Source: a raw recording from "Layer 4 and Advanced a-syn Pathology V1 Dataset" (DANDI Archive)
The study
Mice had alpha-synuclein preformed fibrils, which seed Lewy-like aggregates, injected into primary visual cortex (V1). Neuronal calcium was then imaged there in vivo, in layer 4 at 3-6 months and in another mouse line at a later stage. The file does not say whether this mouse received fibrils or was a control.

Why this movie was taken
It is one of many runs collected to follow V1 activity; this is a spontaneous run, 5 months after injection, in a live Scnn1a-Cre:GCaMP8s mouse. GCaMP8s, mainly in layer 4 excitatory neurons, brightens when they fire; it does not label aggregates. Left: fluorescence at fixed contrast. Right: rise above each pixel's 30th percentile in this clip (dF/F), black 0% to white +124%; speckle is noise and embossed edges are motion. A single imaging plane was recorded at 10 Hz; four raw frames are averaged per movie frame (0.4 s), so fast events are blurred. The clip covers 59.6 s (raw frames 1199-1798 of 3000); 0 s is the clip start, not the run start. Frames were rigidly aligned and smoothed; bleaching was not corrected. No scale is recorded; orientation may be rotated or mirrored.

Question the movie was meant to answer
Which neurons in this field change in calcium during a spontaneous run, when, and how are the changes distributed in space and time?

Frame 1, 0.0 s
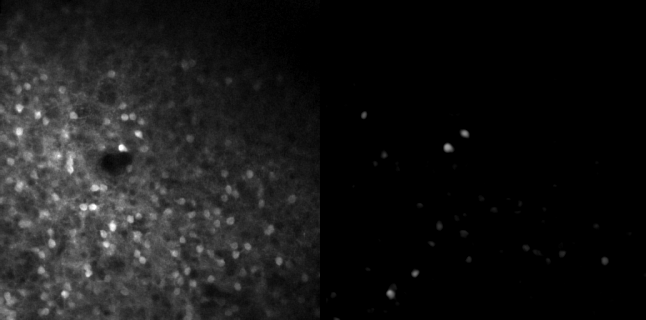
Layer 4 of primary visual cortex is the main thalamic input stage: its excitatory neurons receive visual drive from the thalamus, excite one another, are restrained by local inhibitory cells, and pass activity on, chiefly to layer 2/3. With no stimulus, firing comes from ongoing thalamic and recurrent input and shifts with arousal. Each burst of spikes opens voltage-gated calcium channels, and GCaMP8s in the soma brightens as it binds the calcium, then fades as calcium is pumped out. The run asks which of these cells fire spontaneously, and whether together or separately, in a cortex that may or may not carry seeded alpha-synuclein; aggregates cannot be seen here.

At this moment the population looks sparsely active. Scores of somata express GCaMP8s, yet only a handful stand clearly above their own baseline, notably two beside the dark gap, probably a blood vessel, with a scatter of weaker cells. The active cells are intermixed with quiet ones. Several bright neurons, such as the pair below the gap, show no rise, so their brightness more likely reflects indicator level or sustained calcium than a new event. The neuropil looks silent, but the whole field, including the gap's interior and the dim corner, sits about 10-15% below the clip's own baseline. Weak responses would be hidden, so this darkness shows no population burst but does not prove a quiet network.

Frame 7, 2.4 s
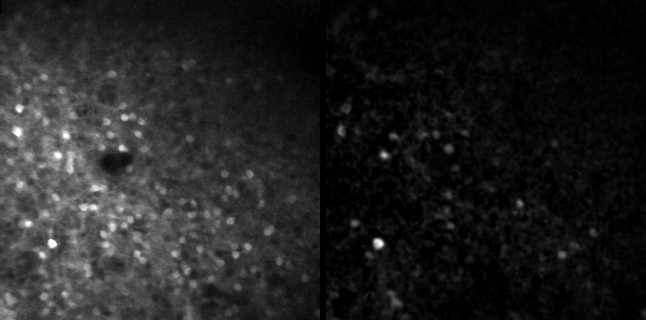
Activity passes from one small set of neurons to another rather than recruiting the layer together, as expected if each cell fires on its own mix of thalamic and recurrent input. One of the starting pair by the gap fades steadily, while the other holds its calcium for about 2 s, probably through repeated spiking. Far across the field, a neuron jumps at 0.8-1.2 s and has lost about two-thirds of its rise by 2.4 s, consistent with a brief burst followed by calcium clearance. A distant neuron on the opposite side instead climbs from 0.4 s to become the strongest responder, suggesting spikes that keep adding calcium; its close neighbour rises too but fades first, so proximity does not enforce matched firing.

The weak, widespread rise by 2.4 s reaches the dim corner and the gap's interior as well, so much of it is a field-wide recovery from the low starting level rather than neuropil input. At 2.4 s the tissue is also smeared along one axis, as a sideways movement during the frame would do, and the somata keep their places. Simultaneous small changes, including the softening of the steady pair below the gap, are therefore uncertain.

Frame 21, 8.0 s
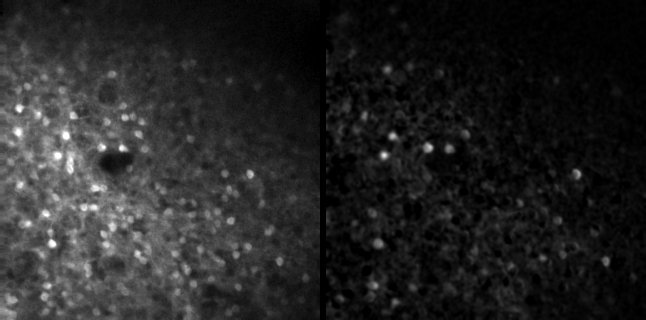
Activity keeps rotating through small, scattered sets of layer 4 neurons, and the cells differ in how long they hold calcium. The strongest responder stays at the display ceiling at about 2.8-4.4 s, then drops by 6.0 s to a modest residual rise, as expected if its spiking slows and calcium is pumped out. A neuron at the gap's edge builds more gradually to about 5.2-6.0 s before declining, probably because spikes continue to arrive. Beside it, another is quiet at 7.2 s but bright at 8.0 s, suggesting a fresh burst. Two cells on the other side of that one stay raised and strengthen by 7.2 s. Across the field, one neuron is active at 6.0-7.2 s and largely spent by 8.0 s, while another there brightens.

At 7.6 s about twenty scattered cells dip together, the gap-edge neuron, the earlier strongest responder and the steady pair among them, while others appear. Neurons cannot clear calcium that abruptly in unison and regain it, so a brief slip in depth is more likely. The diffuse neuropil rise at 8.0 s, with many somata still dark against it, follows that slip, which may exaggerate the newest responses; a shared burst is the weaker reading.

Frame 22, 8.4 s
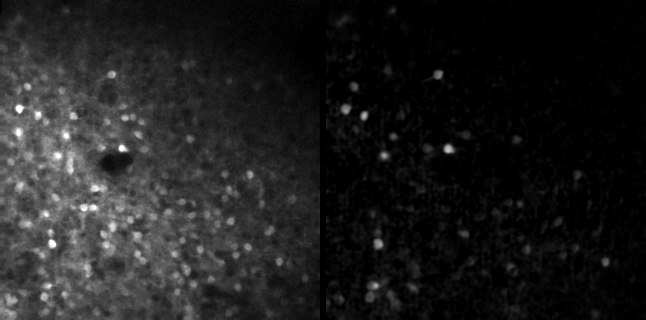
Layer 4 remains sparsely active, and the diffuse neuropil rise has gone within 0.4 s as the steady pair below the gap regains its brightness. That joint reversal supports a transient focal shift at 8.0 s rather than a shared burst. The neuron at the gap's edge that I read as freshly bursting at 8.0 s now nearly vanishes, so much of that signal was probably a different depth briefly in plane.

With focus regained, responses above baseline are more trustworthy. The other gap-edge neuron is stronger, through better focus, renewed spiking, or both. A neuron beyond the gap, away from the steady pair, now stands out with a thin process lit alongside its soma, probably a neurite carrying spike-evoked calcium. Three cells clustered near the edge of the field also rise, perhaps through shared input, although returning focus could contribute to their apparent synchrony. Several distant neurons stay raised across the shift, consistent with continued firing or slowly clearing calcium, while much of the population remains near baseline.

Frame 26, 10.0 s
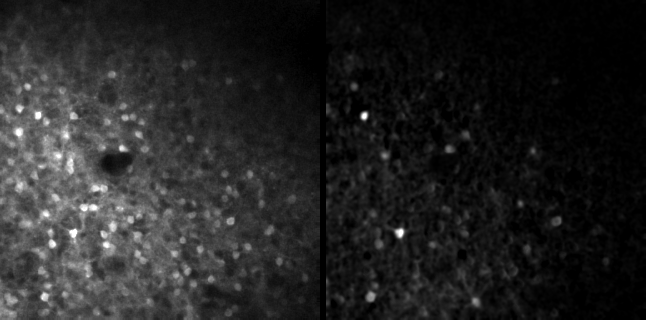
Layer 4 activity keeps changing hands, and neighbouring cells separate in time. The three neurons clustered near the field edge, which I thought might share input, now diverge: one fades by 8.8 s, one flares at 8.8 s and then declines, and the third holds near the display ceiling from 8.8 s through 10.0 s, probably because spikes keep replenishing its calcium. Shared input may have overlapped briefly, but it does not keep them matched.

The gap-edge neuron declines gradually, consistent with slowing spikes and calcium clearance, while its neighbour flares at 8.8 s and fades. Below the gap, two cells rise around 8.8-9.2 s and weaken; a third then appears at 9.6 s and is strongly lit at 10.0 s, suggesting a fresh burst.

The neuropil rises modestly at 9.6-10.0 s. The tissue is smeared along one axis at 9.6 s, a sideways movement, but it is sharp again at 10.0 s when the rise is at its strongest. The rise therefore outlasts the smear and could include shared synaptic or dendritic activity. However, some somata fall dark against it, so slight depth movement remains possible.

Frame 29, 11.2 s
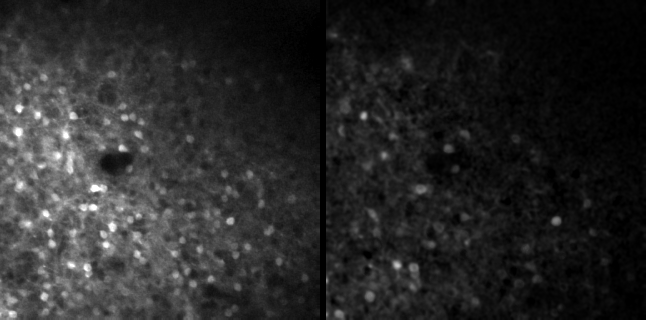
Layer 4 stays sparse, with one strong response ending as another begins elsewhere. The neuron below the gap that was strongly lit at 10.0 s falls through 10.4 and 10.8 s and is nearly at background by 11.2 s, consistent with its burst ending and calcium being pumped out over about a second. A distant neuron, weak at 10.0 s, jumps at 10.4 s, stays high at 10.8 s and is fading by 11.2 s. Its bright rim fits GCaMP8s filling cytoplasm around a dimmer nucleus. The sustained field-edge neuron now declines more slowly, probably with some continued spiking, and the gap-edge neuron remains modestly raised.

At 11.2 s, two nearby neurons farther below the gap light up, as does one just beneath it, suggesting fresh bursts. But neuropil, low at 10.8 s, rises diffusely at the same moment, adding about 10% to the whole field, even in the dim corner and inside the gap. The tissue stays sharp and in register, so sideways movement does not explain it. A depth slip or a field-wide change in signal could, so a shared recruiting input remains tentative.

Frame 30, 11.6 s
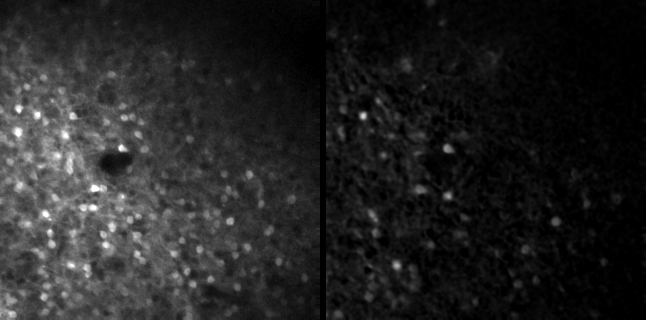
Layer 4 does not sustain a shared event here: the diffuse neuropil rise of 11.2 s falls by about half within 0.4 s, while individual neurons go separate ways. Of the two neurons farther below the gap, one stays strong, probably through continued spiking or slowly clearing calcium, but its neighbour drops to a faint residue. The neuron just beneath the gap weakens only modestly, the established gap-edge neuron strengthens, and another below the gap goes from near background to bright, consistent with a fresh burst. The field-edge neuron keeps declining.

Some of this is probably movement. Embossed texture spreads through the tissue, which marks a sideways slip, and a cell on the gap's lower margin vanishes as several others dim, which would fit a slip in depth. The new cell below the gap may therefore have come into plane rather than fired. This weakens the tentative shared input at 11.2 s; the neurons that stay raised across both frames are the more secure evidence of activity.

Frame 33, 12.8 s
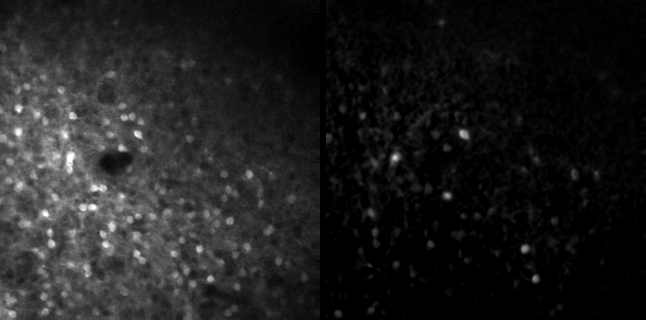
Layer 4 hands activity to a new sparse set of neurons while earlier responders wind down. Two distant neurons, weak at 11.6 s, jump together at 12.0 s and hold through 12.8 s, so a burst in each is likely; shared input is possible, but one coincidence cannot show it. Beside the gap, a neuron brightens at 12.4 s and more strongly at 12.8 s, as spikes probably add calcium. Another, in the bright column on the gap's other side, appears only at 12.8 s, suggesting a fresh burst.

Meanwhile the gap-edge neuron, the strong cell farther below the gap and one toward the field edge fade over about 1.2 s, as calcium clears. One neuron beneath the gap instead stays raised throughout, making continued spiking likely. By contrast, the cell just beneath the gap that lit at 11.2 s falls away by 12.4 s as the embossed texture subsides, so movement may have inflated it, although calcium clearance would look the same; the steady pair stays near baseline. The neuropil falls too after 12.0 s, so the late responses do not ride on a broad population event.

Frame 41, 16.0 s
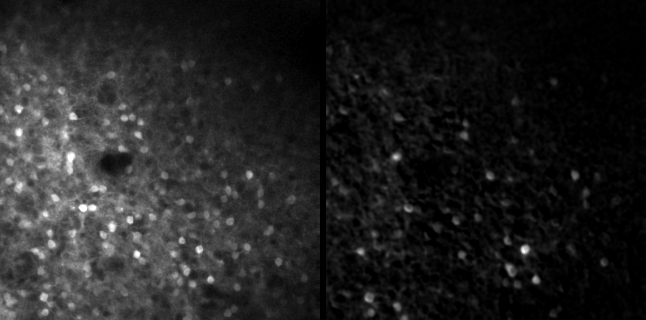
Layer 4 again passes activity along in staggered, seconds-long responses. The neuron beside the gap that was building at 12.8 s peaks at 13.2-14.0 s, then declines to about a third of its peak by 16.0 s, as expected when spiking slows and calcium is cleared. Its close neighbour, barely raised at 14.0 s, peaks at 14.8 s as the first wanes, so any shared or recurrent drive does not lock their timing. A distant neuron peaks at 14.4-14.8 s, overlapping both, then fades. Of the distant pair that jumped together at 12.0 s, one dims by 14.8 s and is bright again at 16.0 s, probably from a second burst, while its partner rises only modestly, which weakens the case for shared drive.

By 15.6-16.0 s embossed texture spreads through the tissue, so many faint new responses may be movement. The bright-column cell dims and returns repeatedly, so its latest rise could be either spiking or a depth shift.

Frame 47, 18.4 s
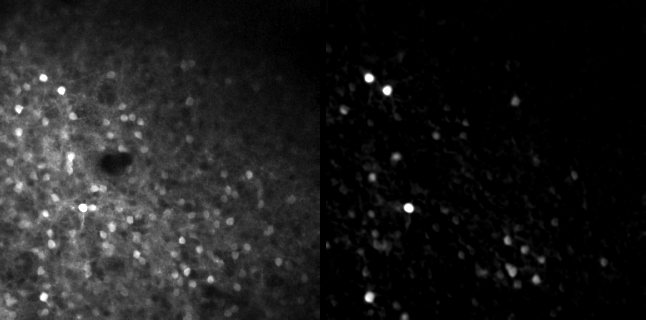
Layer 4 now produces its strongest near-synchronous responses so far, still confined to a few cells. One of two neighbours far above the gap and one member of the steady pair below it jump at 16.8 s; the other neighbour starts then too but climbs more gradually. All three are at the display ceiling by 18.0-18.4 s, as expected if continued spiking adds calcium faster than it is cleared. Shared input or an arousal change could have triggered all three, but sideways smear at 16.4 s may hide their true order.

Firing is the better explanation than movement, because these rises persist while embossed texture and neuropil subside, and the pair's other member does not match its partner. A process below the responding cell also brightens from 16.8 s, probably a dendrite carrying calcium. The steady pair is therefore not simply static: at least one member can fire strongly.

Elsewhere, the bright-column cell peaks at 16.4 s and fades, and the strongest distant responder of 16.0 s declines, while a neuron near the field edge stays raised and climbs to the ceiling.

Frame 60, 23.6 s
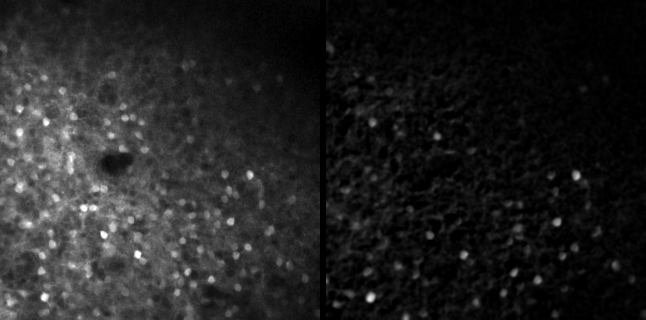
Layer 4's near-synchronous group comes apart, so any shared trigger set the onset but not the duration. One of the two neighbours far above the gap drops sharply by 19.2 s, while the other stays high to about 20.0 s and then declines. The responding member of the steady pair holds near the ceiling until about 21.2 s, falls by 22.0 s and is almost spent at 23.6 s. Each probably stopped spiking at a different time, leaving calcium pumps to clear the rest.

Meanwhile, a distant neuron jumps by 18.8 s, peaks near 19.6 s, fades to less than half by 21.6 s and brightens again at 22.0 s, suggesting a second burst; a further rise at 23.6 s is less secure. Its neighbour instead appears at about 20.0 s, stays strong and is brightest at 22.4-22.8 s. Two cells below the gap brighten later, while the field-edge neuron remains raised throughout, making repeated spiking likely.

At 23.6 s neuropil rises broadly around dark somata. The steady pair remains visible, so shared input is possible, but the embossed texture leaves movement equally plausible.

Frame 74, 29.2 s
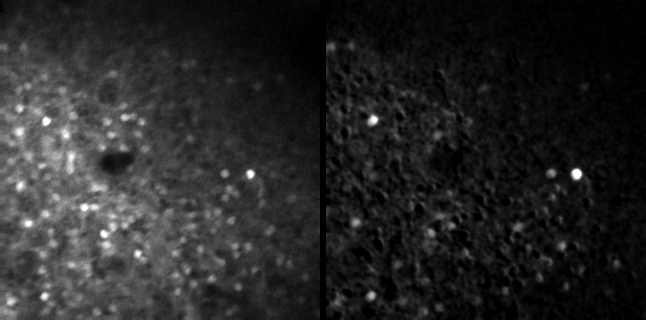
Layer 4 keeps its activity sparse and staggered, with some neurons bursting once and others building over seconds. A distant neuron bright at 23.6 s drops to near baseline by 25.6 s, stirs at 27.2 s, leaps by 28.0 s and stays close to the display ceiling through 29.2 s: its calcium was cleared, then new spiking refilled it. Its close neighbour rises first, by 27.2 s, but stays modest, so nearby input may overlap without matching their output.

On the other side of the gap, a neuron near the field edge jumps at 25.2 s, keeps climbing to about 26.8 s and then fades over about 2 s, suggesting repeated spiking that tapers. Another above it climbs unevenly to its maximum at 27.6-28.4 s, probably also through repeated spiking, while the gap-edge cell fades.

The streaked texture strengthens at 24.4 s and then subsides, favouring movement over shared input at 23.6 s. At 29.2 s the tissue smears mainly along one axis and many somata turn dark against raised neuropil, so it has probably moved sideways, perhaps with some change of depth; the two strongest responses were already established at 28.0 s, so they are probably real firing.

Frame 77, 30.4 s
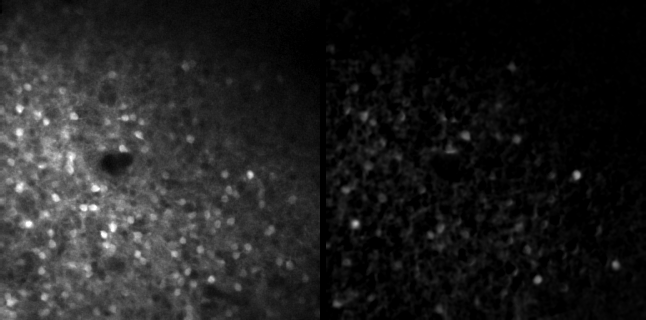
Layer 4 winds down its last strong bursts without a replacement of similar strength. The distant neuron at the display ceiling stays high at 29.6 s, then declines through 30.4 s, while its weaker neighbour is nearly gone by 30.4 s; both fit slowing spikes and calcium clearance, with less calcium to remove from the neighbour. Across the gap, the neuron that had climbed to its maximum falls to about a quarter of it by 30.4 s, and one near the field edge also fades. Movement may have steepened these losses.

Another field-edge neuron dips at 29.6 s, jumps at 30.0 s and has slipped back by 30.4 s, so a brief burst or returning sharpness could explain it. Two distant neurons and one beyond the gap appear by 30.0 s and persist, making modest new firing plausible.

The neuropil subsides, dark somata largely disappear and cell outlines sharpen. The smear stays mainly one-directional but changes direction between 29.2 and 29.6 s, as expected if the tissue was shaken sideways rather than simply carried out of focus. Cells first lit at 30.4 s, such as one beside the gap, remain uncertain.

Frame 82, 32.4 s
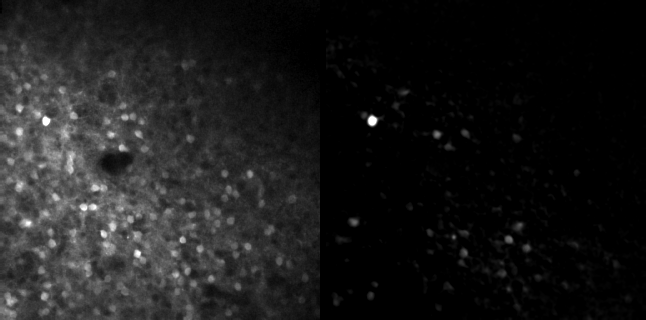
Layer 4 ends its lull when two adjacent neurons, on the opposite side of the gap from the weakly labelled corner, burst in turn. The first jumps by 30.8 s, stays high at 31.2 s and is down to about a third by 32.0 s, consistent with a brief burst and calcium clearance. Its neighbour, the same cell that peaked near 28 s and has just wound down, is only faint at 31.2 s, leaps to the display ceiling at 31.6 s and stays there through 32.4 s, so spikes are probably still arriving. The first could have helped excite the second, or both could share input with different thresholds; one sequence cannot separate these. Movement is unlikely, since both somata are visible together at 31.6 s.

The neuropil meanwhile falls to a low level. The dim corner darkens with it, so part of that fall is field-wide, but no population event accompanies this firing. The cell beside the gap that I called uncertain at 30.4 s strengthens at 30.8 s and fades slowly, favouring real activity; a nearby one rises from 32.0 s. Below the gap, another climbs from 31.6 s, while the distant responders wane and the field-edge neuron declines gradually.

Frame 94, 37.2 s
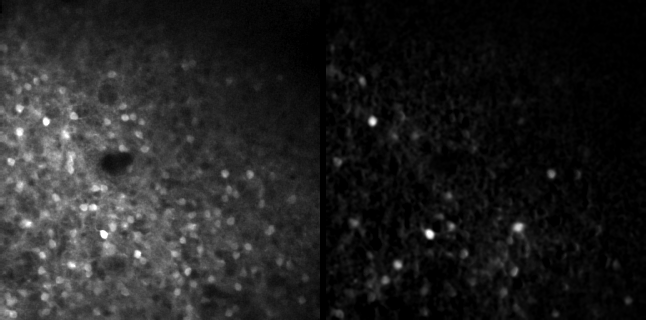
Layer 4 now pairs one unusually long response with a slower build-up in another group below the gap. The second of the two adjacent neurons stays at the display ceiling until about 36.0 s, then declines but remains clearly raised at 37.2 s. Holding calcium for over 5 s probably takes repeated spiking, although saturation hides any variation; its partner does not rejoin it.

Below the gap, a weakly active neuron grows through 34.8 s, pauses at 35.6 s and reaches the ceiling at 36.4 s, suggesting sparse spiking followed by a stronger burst. A neighbour and a cell farther below rise from 34.0 s but plateau lower, while a more distant neuron strengthens mainly from 35.6 s. Overlapping input could bias this group toward firing, but their different rises argue against one common trigger. Meanwhile, the two cells beside the gap lose calcium.

The whole field dips by roughly a tenth at 32.8 and 35.2 s, so small pauses then may not mean less firing. Streaked texture at 34.0 s suggests movement, but these responses persist when it clears at 35.6 s. The neuropil rise at 36.4-37.2 s, with the steady pair still sharp, could reflect weak shared input or residual movement.

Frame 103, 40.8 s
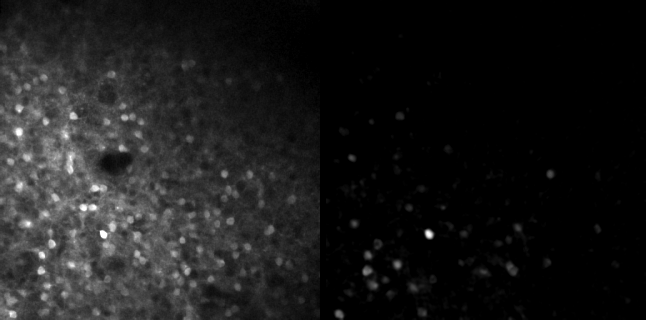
Layer 4 shifts from the long response far above the gap to a sustained one below it. The neuron that had held the ceiling for seconds, still bright at 37.2 s, decays through 38.4 s to about a third by 39.2 s and is nearly spent by 40.4 s, as expected once spiking slows and pumps clear its calcium. The neuron below the gap instead stays near the ceiling from 36.4 to 40.8 s, probably through repeated spiking, while the more distant one that rose with it falls to about half by 39.2 s. Their overlapping input, if any, did not sustain both.

Near the field edge, a neuron rises from 38.4 s, peaks around 39.2-39.6 s and declines; another cluster lower down is clearest at 40.8 s. One neuron beyond the gap flashes with its process at 37.6 and 40.0 s, so brief bursts or depth shifts could both explain it; the embossed texture at 40.0 s makes that second flash less secure.

By 40.8 s the neuropil drops sharply, leaving isolated somata. Quieter shared input is possible, but the drop reaches the weakly labelled corner, so a field-wide change in signal may contribute and exaggerate simultaneous declines.

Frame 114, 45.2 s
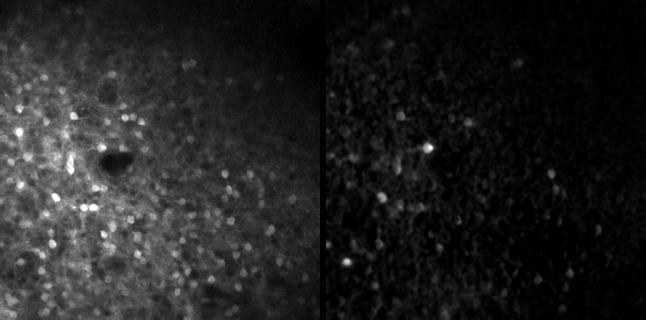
Layer 4 ends its sustained response below the gap and, after a lull, starts a different sparse set. The neuron that held the ceiling until 40.8 s loses calcium gradually, to a modest rise by 42.4 s and almost nothing by 45.2 s; that slow fall suggests tapering spikes rather than an abrupt stop. The lower cluster fades over the same seconds. A distant neuron meanwhile appears at 42.4 s and is largely spent by 43.2 s, when one above the gap flares and then weakens, although streaked texture makes its peak less certain.

Two neurons, one beside the steady pair and one nearer the field edge, rise by 44.4 s and strengthen by 45.2 s, so spikes are probably adding calcium. A cell on the gap's margin jumps at 45.2 s alone, suggesting a burst, but embossed texture returns then and depth movement remains possible.

The neuropil recovers by 41.6 s and dips again at 43.6 s, so the 40.8 s drop was transient and did not mark lasting quiet.

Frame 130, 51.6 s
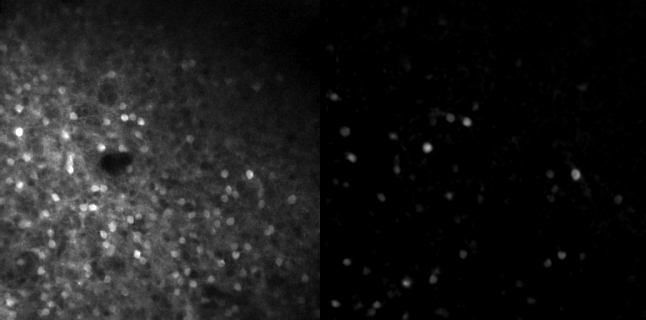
Layer 4 stays sparse, but one neuron now shows two separable bursts. The gap-margin cell, which I called uncertain at 45.2 s, loses calcium gradually through 47.2 s and is faint by 48.4 s. It returns to the ceiling at 49.6-50.4 s and is fading by 51.6 s. That clearance and refilling favours real firing both times, since the rise at 49.6 s comes without embossed texture.

Near the field edge, a neuron only modestly raised at 46.4 s is close to the ceiling by 47.2 s with its processes lit. This suggests a burst strong enough to raise dendritic calcium, which clears before most of the somatic signal. A distant neuron peaks at 47.2-47.6 s and drops by 48.4 s; its neighbour fires separately, bright at 51.6 s with a thin process. A cell above the gap stays raised from 46.4 s on, strongest near 48 s, probably through repeated spiking.

Neuropil rises with embossed texture at 50.4 s, favouring movement, then falls very low. As at 40.8 s, most of the field dims, so small declines at 51.6 s may not mean less firing.

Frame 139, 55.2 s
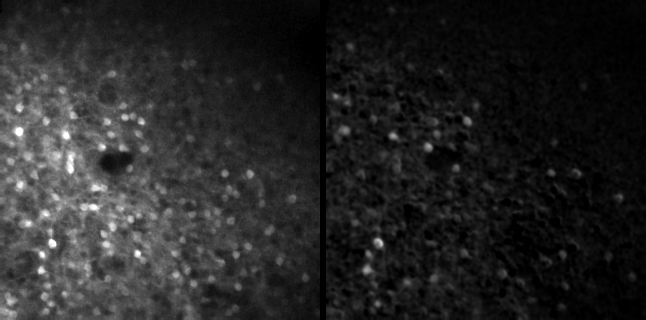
Layer 4 engages several separate neurons within about 2 s, each with its own rise and decay. Near the field edge below the gap, one cell stirs at 52.0 s, lights its processes by 52.8 s and reaches the ceiling at 53.2 s, as repeated spiking would load soma and dendrites with calcium; it stays high at 54.4 s, then declines. Above the gap's level, a field-edge neuron and one nearer the gap both rise by 52.8 s, the latter with a thin neurite. A cell below the gap leaps only at 53.6 s and fades over the next second.

Across the field, the bright neuron of 51.6 s wanes while its neighbour peaks at 53.6 s, again without matched firing.

The gap-margin cell clears by 53.6 s and reappears at 55.2 s, but embossed texture and raised neuropil then favour movement, leaving a third burst uncertain. A field-edge cell newly bright at 55.2 s stands well above that texture, so firing is more likely there.

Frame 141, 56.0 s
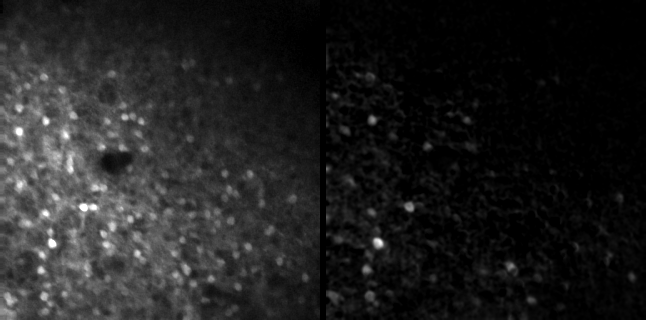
Layer 4 adds a fresh burst in one member of the steady pair below the gap while its partner stays near baseline. The responding neuron is quiet at 55.2 s, just rising at 55.6 s and clearly raised at 56.0 s, so calcium climbs over about 0.4-0.8 s, as a short run of spikes would produce. The process beneath it stands out, as in the 18 s response, so this may be the same neuron firing again. The tissue is still smeared sideways at 56.0 s, which would weaken both cells rather than raise only one.

The field-edge neuron that I favoured as firing at 55.2 s stays strong as embossed texture and neuropil subside, which supports repeated spiking. Two cells near it differ: one peaks at 55.6 s and declines, while another flares then and quickly weakens. Far across the gap's level, a neuron builds through 56.0 s.

The gap-margin cell persists at 55.6 s before fading, so its third response remains possible. Two neurons beyond the gap vanish by 55.6 s, more likely through movement than calcium clearance.

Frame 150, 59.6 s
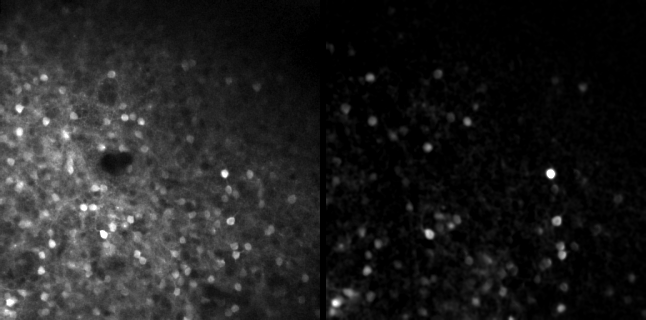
Layer 4 now produces the most widely shared onset of the clip before activity moves across the field. At 56.4 s at least five scattered neurons, most of them below the gap, rise in one step, with glow in the tissue among them. The strongest then decays over about 1.5 s, and others last into the next frames or longer, as calcium clearance or continued spiking would give but a one-frame depth flash would not. The tissue is sharp at that moment, although it had been smeared at 56.0 s, so returning sharpness may add weaker cells. A brief shared input is therefore plausible, but it reaches only part of the field.

The field-edge neuron and one farther below also reach the ceiling at 56.4 s and fade from 58.4 s at different rates. The steady pair's responding neuron peaks around 57.2-57.6 s with its lower process lit, then falls to a small residue by 59.6 s, while its partner stays near baseline. The gap-margin cell, faint at 56.8 s, climbs to a peak near 58.4 s and declines, a clear further burst.

By 58.4 s a distant neuron has leapt to the ceiling and stays there. Several cells beyond it rise more modestly, and at the field's far corner a soma and the tissue around it brighten together, perhaps its dendrites or neighbouring cells. A neuron below the gap follows by 58.8 s. The field stays mixed to the end, with no clear population-wide burst.

